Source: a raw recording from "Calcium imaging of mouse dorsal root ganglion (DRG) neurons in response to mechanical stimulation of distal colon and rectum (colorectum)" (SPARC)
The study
The authors image dorsal root ganglia (T12 to S1) kept ex vivo with their nerves and the attached mouse colorectum, in 32–34°C Krebs solution, to characterise how colorectal sensory neurons respond to mechanical and chemical stimuli and where they lie.

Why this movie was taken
It is one of many recordings across ganglia, mice and stimuli, not chosen for what it shows. This is the S1 ganglion of a male, 25.8 weeks, saline group. VGLUT2 sensory neurons express the calcium sensor GCaMP6f (brighter when calcium rises); widefield. The stimulus, read from the file name, is probably graded colorectal distension (15 to 60 mmHg); onset times are not recorded. Only a small share of the neurons serve the colon. Top: fluorescence as deposited, reduced in size. Bottom: same field, aligned, each spot's rise over its baseline relative to its surroundings (black none, white 4%), lightly smoothed in space and time, one contrast throughout; field-wide changes are hidden, and movement, focus shifts or debris can light it up. Rings or crescents when tissue shifts are probably dust. 175 frames, one in 12 of 2100, over about 35 s (timed from this mouse's other recordings); brief events can be missed. Scale not recorded.

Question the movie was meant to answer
Do any cells in this ganglion change calcium during the recording, and if so where, when and for how long?

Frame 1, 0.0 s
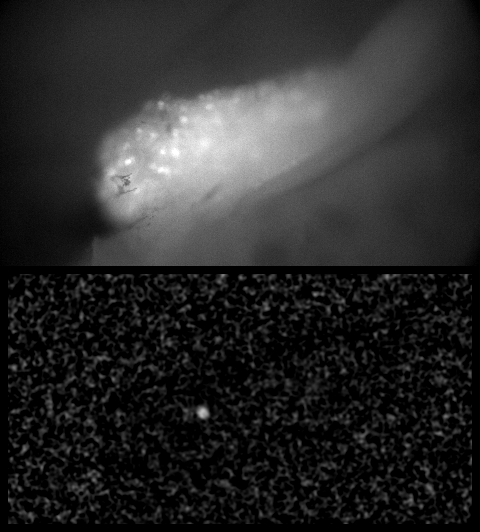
The S1 dorsal root ganglion holds the cell bodies of sensory neurons whose axons run out to peripheral tissues, a small share of them to the colorectum, and centrally to the spinal cord. When the colon wall stretches, mechanically gated channels in the endings of colonic afferents depolarise them and spikes travel toward the cord. Spikes that invade the soma open voltage-gated calcium channels, and GCaMP6f in VGLUT2 neurons reports the calcium entry. Distension, if the file name is read correctly, should therefore pick out a few scattered somata, with each neuron's threshold and adaptation setting when and how long it responds.

The ganglion tapers into its nerve, and individual somata stand out mainly toward its blunt end. Their brightness alone does not mean firing, since expression, resting calcium and depth also set it. One neuron is already above its baseline: a compact, soma-like spot in the change map, by roughly 3%, overlies a soft-edged bright patch beside the cluster of distinct cells, so it probably lies slightly deep. It may be firing spontaneously, or clearing calcium from activity before the recording; without a known onset, distension cannot be credited. No other soma clearly rises above the noise, so the visible neurons look otherwise quiet.

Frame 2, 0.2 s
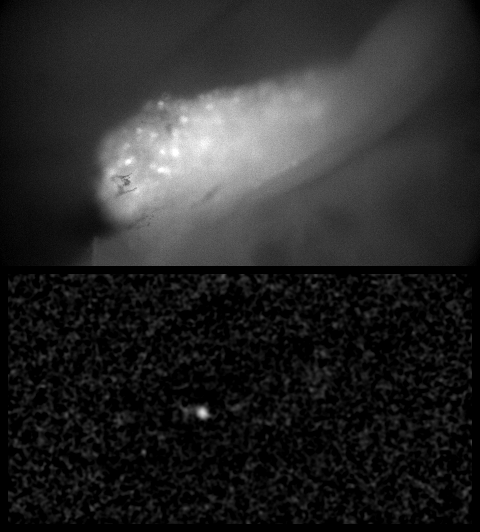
The same neuron keeps its calcium raised. Its compact signal stays in place and is as strong as before or marginally stronger, though that difference is within what noise and smoothing could produce. Holding level slightly favours continuing calcium entry, probably from ongoing spikes, over simple clearance of an earlier load. The test is weak, because somatic calcium and GCaMP6f commonly take from several tenths of a second to seconds to fall, so 0.2 s is too short to separate the two.

A faint haze beside the soma, on the side of the distinct cell cluster, appears in both frames. It is drawn out rather than round and stays below 1%, so it is probably the edge of a dust mark on the optics, past which the tissue has shifted slightly, and not a second responding cell. No other soma has joined, so there is still no sign of a distension-driven group response.

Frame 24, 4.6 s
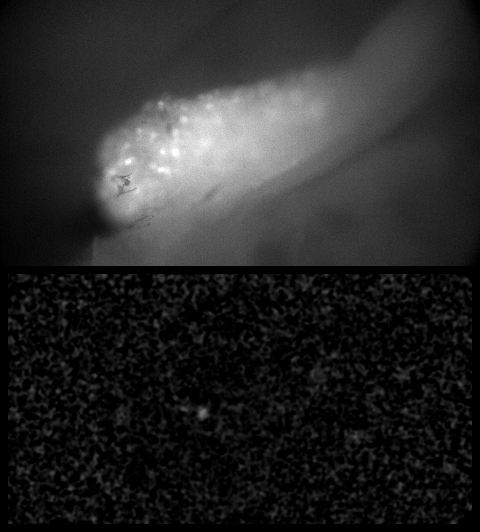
The neuron fired again, or fired faster, before its calcium began to fall. Its signal dipped by about a fifth by 0.8 s, then climbed to its strongest at about 1.6 to 2.4 s, where it reaches the 4% ceiling of the change map; the fluorescence itself stands about 5% above rest. It then declined, with a brief shoulder near 3.4 to 3.6 s, to under half its peak by 4.6 s. The renewed rise weakens simple clearance of a load from before the recording and points to fresh calcium entry, probably a burst of spikes invading the soma. In a closely matching preparation, single spikes raise somatic GCaMP6f by more than 3% and the signal recovers within 1 to 2 s (PMC6513768), so a handful of spikes could produce this peak, and the shoulder and slower fall suggest firing that tapered while pumps, exchangers and mitochondria cleared calcium.

The faint streak beside it, toward the distinct cell cluster, holds nearly steady while the soma rises and falls. It follows neither phase of the burst and has the curved outline of a dust edge, so it gives no evidence of a second active cell. No other soma clearly joins, so spontaneous firing is as plausible as a distension response.

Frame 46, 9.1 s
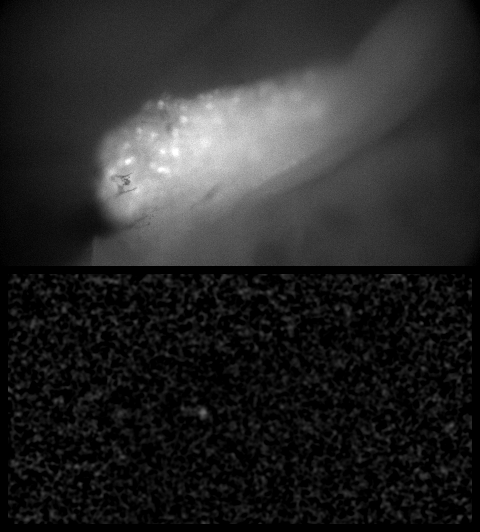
The neuron fired a second discrete burst, so it is working intermittently rather than simply winding down. Its calcium kept falling until the soma barely stood above the noise at 5.8 s, then rose within 0.8 s to about 3.4% at 6.6 s, a smaller peak than the first, and declined to under half of that by 9.1 s. This fits a brief spike train invading the soma. Both bursts decay with a time constant near 2 s, slower than the 1 to 2 s return to baseline reported for spikes in similar somata (PMC6513768), so a few late spikes or slow clearance probably prolong them. The peaks lie roughly 4.5 to 5 s apart. Spontaneous bursting could produce this. So could a colonic afferent following pressure steps, which last 5 s each in a closely matching protocol (PMC6513768), but two peaks cannot establish a rhythm or a stimulus.

The faint streak toward the distinct cells is there whether the soma is dim or bright, as expected of a dust edge and not of light from this cell or a weakly active neighbour. A diffuse patch near the blunt end holds near 0.6% throughout the interval, with no burst-like rise or fall. So steady a signal suits bleaching or a slow focus change better than firing.

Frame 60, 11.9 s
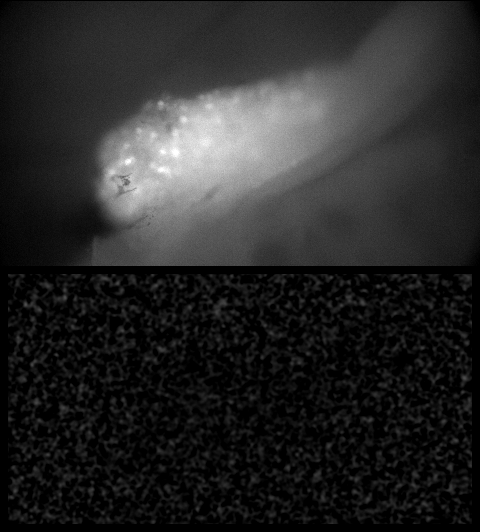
The active neuron has returned to rest, its first clear silence of the recording. Its soma faded from under half of its last peak at 9.1 s to near the noise by about 10.1 to 10.5 s, and nothing stands out there by 11.5 to 11.9 s. Pumps, exchangers and mitochondria have probably cleared the burst's calcium with little new entry from spikes, though single spikes could go undetected. Had the earlier 4.5 to 5 s spacing been a steady rhythm, another burst would have been due by about 11.8 s; none is visible, which weakens regular bursting but still allows irregular firing or a stimulus that has ended or been adapted to.

The faint streak toward the distinct cells outlasts the soma and disappears only at about 11.3 s, just as the image shifts by a small step. Its loss follows the tissue's position and not the neuron's calcium, so it was the edge of dust and not a slower-clearing neighbour. No other soma responds.

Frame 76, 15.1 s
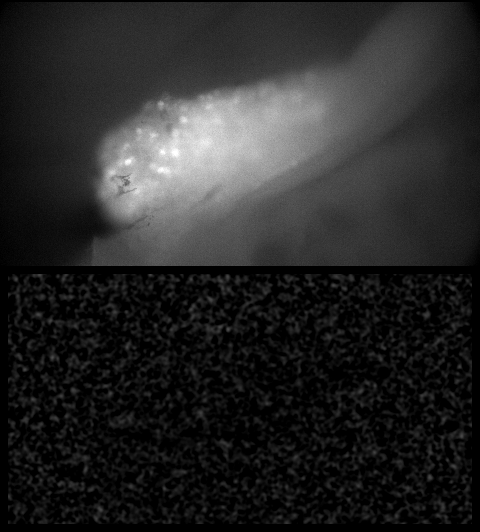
The active neuron stays at rest, with little or no spiking that GCaMP6f can report. From 11.9 to 15.1 s its soma never clearly rises above the noise, so at least 8 s have passed since the burst that peaked near 6.8 s. That argues strongly against a steady 4.5 to 5 s rhythm and leaves irregular spontaneous bursting, or a drive that has ended or been adapted to, as the likelier explanations.

By 15.1 s very faint patches lie near this soma and near the blunt-end cells, but they are no stronger than flicker elsewhere and do not count as responses. The streak toward the distinct cells has not returned.

No other soma joins, so no group of afferents is being visibly recruited. This cannot show that the colon is undistended: its few afferents in this ganglion may be below threshold, out of focus, or firing too sparsely to detect.

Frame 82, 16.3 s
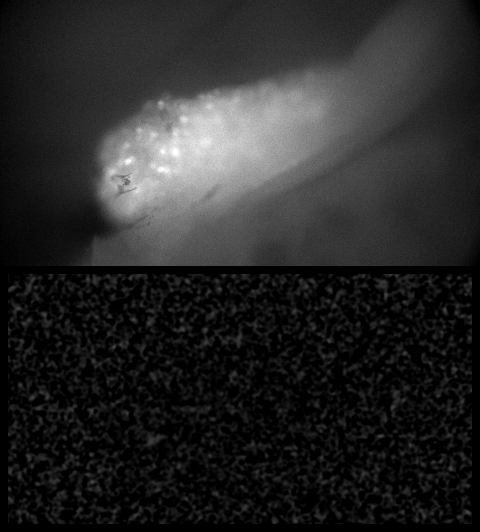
A second neuron may be making a small calcium rise, although the evidence is still marginal. A faint compact spot appears at about 15.3 to 15.5 s at the edge of a bright pair of distinct somata toward the blunt end. It is clearest at 15.9 to 16.1 s, at only about 1%, where it is the strongest spot in the field, and is still there but more diffuse at 16.3 s. Holding one place for about a second sets it apart from the surrounding flicker, though temporal smoothing makes noise linger too. If real, it probably reflects one or a few spikes invading a soma. The image was steady when the spot appeared and slipped only at about 16.1 to 16.3 s, so a shift of the bright cells' edges does not explain its start, though it may contribute to its later spread.

The neuron that burst earlier remains at rest, now about 9.5 s after its last peak. The faint patches at 15.1 s near it and near the blunt-end cells did not develop, so they were probably noise. One weak candidate is not group recruitment and cannot be tied to distension.

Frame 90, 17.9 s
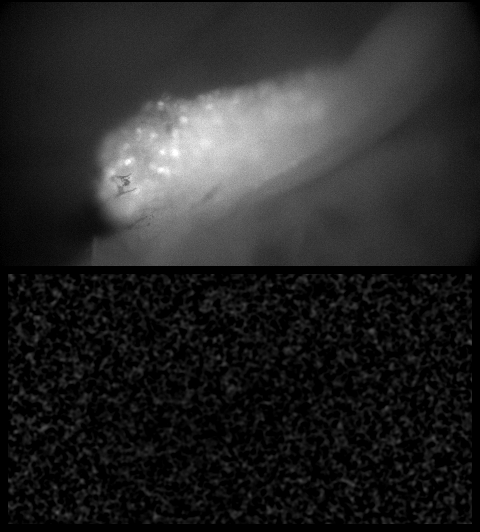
The possible second neuron did not develop into a sustained response. Its faint signal beside the bright pair of somata weakens from 16.5 s and sinks into the noise by about 17.3 to 17.7 s, so it lasted some two seconds at 1% or less. A rise over a few tenths of a second and a slower fall would suit one or a few spikes, but so small a single event remains unconfirmed.

The ganglion meanwhile slips back to where it lay at the start, and a weak, elongated patch returns exactly where the faint streak was, from about 16.3 to 17.5 s. It vanishes by 17.7 s, when the ganglion shifts again. Its coming and going with tissue position marks it as the edge of dust and not a weakly active neighbour. The bursting neuron shows no burst of its earlier size, now about 11 s after its last peak. By 17.9 s no soma stands out, so any distension present is not visibly recruiting afferents here.

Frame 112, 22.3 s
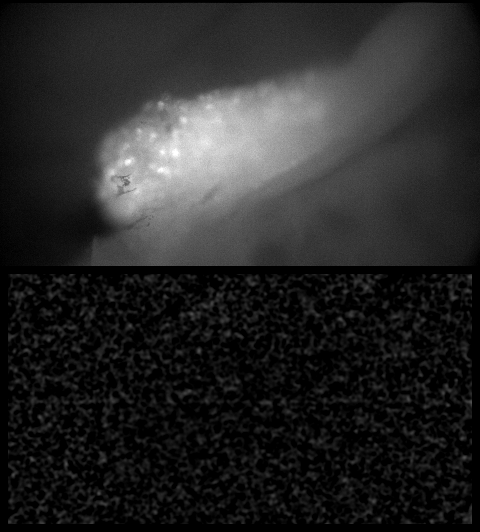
The visible neurons stay at rest, with no soma making a calcium rise that stands clear of the noise between 17.9 and 22.3 s. The neuron that burst earlier shows no new event about 15.5 s after its last peak, so its two bursts now look like an isolated episode. Its drive probably ended or adapted, or it fires spontaneously at long, irregular intervals.

The ganglion sits slightly displaced throughout this interval, and a thin, curved streak beside the distinct cells, clearest at about 20.9 s, persists with that displacement. It lies on the opposite side of the same ring-like mark from the earlier streak, as a fixed dust ring would when tissue moves behind it. It lacks a rounded soma shape and the fast rise and slow decay of the bursts, so it is not a calcium signal. Patches about as strong, near 18.7 and 20.1 s, lie outside the ganglion, where there are no somata, so signals this weak cannot be read as firing. There is still no visible recruitment of afferents to link to distension.

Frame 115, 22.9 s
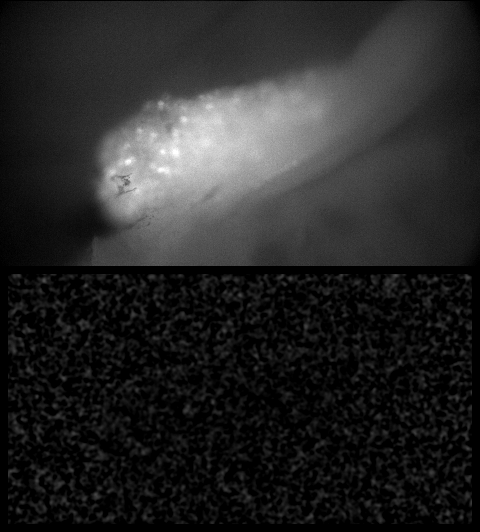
The visible neurons remain at rest while the ganglion slips back toward its earlier position at about 22.7 s. The curved streak seen with the displacement fades as it does so. At 22.9 s a faint patch of about 1% appears beside the distinct cells, but it lies about one and a half soma widths from the neuron that burst earlier, exactly where the first dust streak lay, and that neuron's own signal stays at baseline. The patch is therefore the dust edge exposed again by the movement, and not the start of a third burst.

The neuron has now been quiet for about 16 s since its last peak. No other soma rises, so there is still no group recruitment to link to distension.

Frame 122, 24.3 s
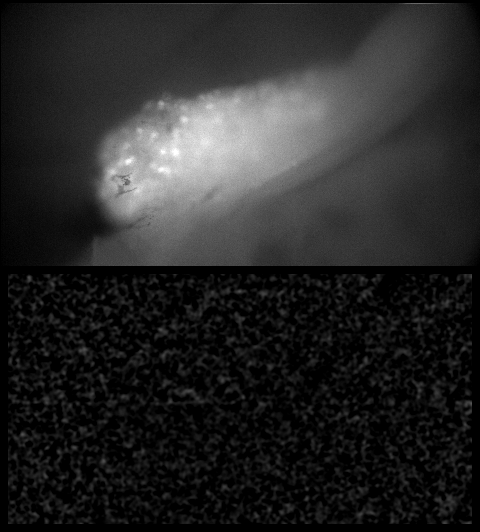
The earlier bursting neuron remains at rest about 17.5 s after its last peak. Nothing rises at its soma between 22.9 and 24.3 s, though one or two spikes could go unseen, and the weak patch beside it fades without growing as a burst would.

At 24.3 s the ganglion shifts again, this time abruptly. The change map regains a curved streak over the ganglion and a thin, straight line that crosses the whole field, while a blank margin opens at the edge of the recorded image, where a shift has been corrected. Active somata should light up as compact spots. The streak is a dust edge, and the line runs past the tissue on both sides, so it is probably a seam of the camera; neither shows firing. A pressure step could tug the ganglion through its nerve, but bath or stage movement could do the same. Colonic contraction is a weaker candidate if the Krebs contained nifedipine, as it does in a closely matching preparation (PMC6513768), because L-type calcium channel block relaxes gut muscle. No soma responds with the shift.

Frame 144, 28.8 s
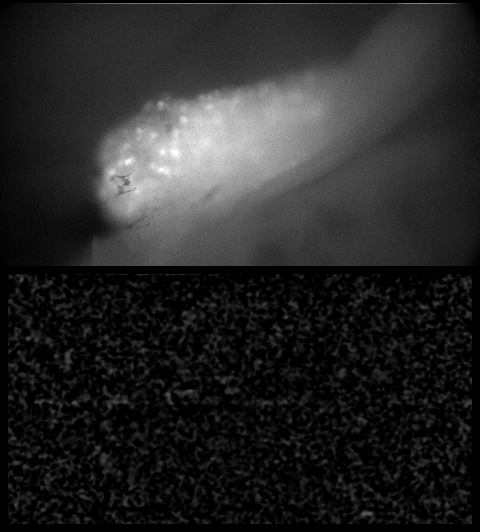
The visible neurons stay at rest while the ganglion remains displaced, so this interval shows position rather than firing. Curved streaks near the distinct somata persist from 24.3 to 28.8 s at roughly 1%, strongest at about 26.6 s, and trace the edges of two ring-like marks without ever filling into a soma-shaped spot or falling away as the two bursts did. Held, crescent-shaped signal with a straight line running across the whole field, past the edges of the tissue, fits dust and a camera seam sitting off their baseline position relative to the tissue. The displacement is small, about a third of a soma's width. A sustained pull through the nerve could hold the ganglion there, but slow bath or stage drift explains it equally well.

The neuron that burst earlier lies clear of the arcs and stays at baseline about 22 s after its last peak, so a burst like its earlier two would have been seen. No other soma responds, so there is still no visible recruitment.

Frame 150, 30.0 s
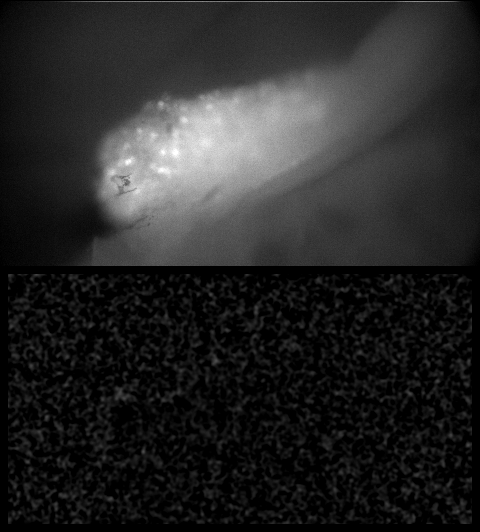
The ganglion slips back toward its earlier position, and its neurons stay at rest. The thin arcs beside the distinct somata fade from 28.8 s and are gone by about 29.2 to 29.4 s, together with the straight line across mid-field, while the blank margin at the image edge narrows. Losing all three together supports displacement rather than calcium as their source. Falling pressure in the colon could release tension on the nerve, but bath or stage drift could do the same.

The neuron that burst earlier stays at baseline through the return movement, about 23 s after its last peak.

A diffuse patch of just under 1% along the rim of the blunt end, clearest from 29.6 to 30.0 s, and small spots near the surface debris and along the ganglion's edge come and go. All lie at sharp brightness edges and appear as the tissue settles, so residual movement explains them better than firing in new afferents.

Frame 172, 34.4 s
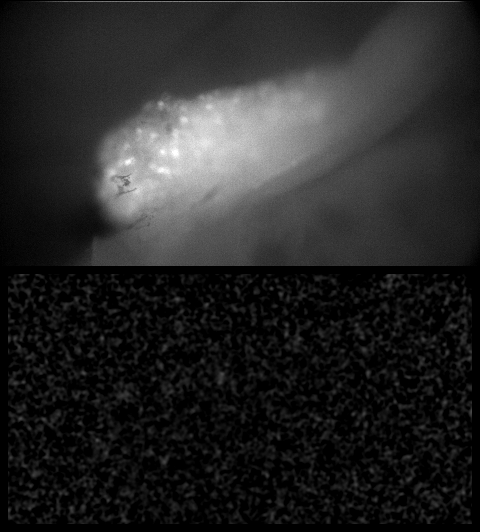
The visible neurons remain at rest as the recording nears its end, with no soma making a burst-like calcium rise from 30.0 to 34.4 s. The diffuse patch at the blunt-end rim thins but lingers without a clear rise and decay, and a weak spot by the surface debris, around 32.2 to 33.6 s, fades again. Both lie along strong brightness edges, so residual displacement or noise explains them better than firing.

At 34.4 s a faint, slightly elongated spot of about 1% stands out in the main body, but it lies about four soma widths from the neuron that burst earlier, whose own signal stays at baseline. It has hovered near 0.6% since about 32.4 s with no sharp rise. The same place brightens slowly in another recording of this focal plane, so a slow focus change or uneven bleaching is likelier than spikes.

So far only one neuron has clearly responded: calcium already raised at the start, peaks near 2 and 6.6 s, then rest from about 11 s. Spontaneous firing and a brief, adapting response to distension both remain possible, and no group of afferents was visibly recruited.

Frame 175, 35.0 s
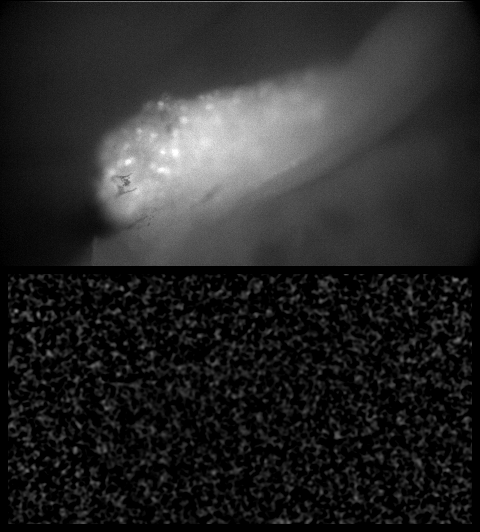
The neurons end the recording at rest, and no third burst appears. The neuron that burst earlier stays at baseline, while the faint, slowly brightening spot several soma widths away spreads into a weak haze by 34.6 to 34.8 s and is lost by 35.0 s; both bursts built to several percent. A small patch near the surface debris at 34.6 to 34.8 s also sinks into the flicker. The grain strengthens at 35.0 s even outside the ganglion, probably because smoothing has fewer frames to average at the end, so it is not activity.

Across the 35 s, one neuron beside the distinct somata clearly changed its calcium, with peaks near 2 and 6.6 s and no confirmed event after about 11 s. Its long silence fits sparse spontaneous bursting or a brief, adapting mechanical response; the missing stimulus timing leaves both open. Other visible VGLUT2 neurons were not detectably recruited, as expected if few serve the colon: about 3% of such neurons in the L5 to S1 ganglia were traced to it in one study (PMC6513768). Deep or sparsely firing afferents could still be missed.

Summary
Sensory neurons in the S1 ganglion carry signals from peripheral tissues to the spinal cord. Spikes that invade a soma open voltage-gated calcium channels, and GCaMP6f reports the calcium entry. In this movie one VGLUT2 neuron, a soft-edged soma beside the distinct cells, was clearly active. Its calcium signal was about 3% above baseline at 0.0 s, peaked at 4 to 5% at 1.6 to 2.4 s, and fell almost to the noise by 5.8 s. It rose again to about 3.4% at 6.6 s, then faded to rest by about 11 s. The fast rise and the fall with a time constant near 2 s fit a brief spike train followed by calcium clearance. No confirmed event followed in that neuron, and no other soma clearly responded. Arcs beside the distinct cells, before about 11 s and again at 16.3 to 17.5, 17.7 to 22.5 and 24.3 to 29.2 s, came and went with small image shifts and are dust edges, not cells. Distension may have driven the early activity, but spontaneous firing remains possible.

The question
Yes, one cell changes its calcium. It lies in the main body of the ganglion beside the distinct somata, and is already raised at 0.0 s, so its onset was missed. It peaks at 1.6 to 2.4 s and 6.6 s, nearly reaches baseline between them at 5.8 s, and is silent by 11.5 to 11.9 s. One weak candidate, a compact spot near 1% beside a bright pair of somata toward the blunt end from about 15.3 to 17 s, may be a second neuron firing once or a few times, but remains unconfirmed. Patches at 22.9 and 34.4 s do not hold up: the first is a dust edge and the second a slow drift, and neither lies on the active neuron. The movie answers the question clearly for this neuron, but only partly for the ganglion, because deep, weak or brief responses could be missed. It cannot show what caused the activity, since stimulus onset is unknown.

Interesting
1. The neuron peaked twice, about 4.5 to 5 s apart, then stayed quiet for over 20 s. The spacing is close to the 5 s pressure steps of a closely matching protocol (PMC6513768), but continued steps to higher pressure should have driven a muscular afferent further, so irregular spontaneous bursting is as good an explanation. In a mucosal-shear recording of the same focal plane, the same soma is quiet for almost 12 s and then fires together with a second neuron. That shared onset suggests it may serve the colon, although stimulus timing is missing there too. Repeated distension and shear with synchronised pressure records and no-stimulus controls would test it.

2. The brightest, most distinct somata stayed quiet while a softer-edged one fired. Their brightness may reflect high expression, shallow depth or raised resting calcium, perhaps from injury. I am confident of the contrast, but not of its cause. Depolarising with high potassium would show which cells can still respond, and a viability dye would reveal damage.

3. The ganglion shifted in several small steps, by about a third of a soma's width at most, without visible recruitment. A pressure step could have pulled on the nerve, but stage or bath drift is as likely, and colonic contraction less so if nifedipine was in the Krebs, as in a closely matching preparation (PMC6513768). I am confident of the shifts and unsure of their source. Filming the colon alongside ganglion position, with the pressure recorded, would test it.

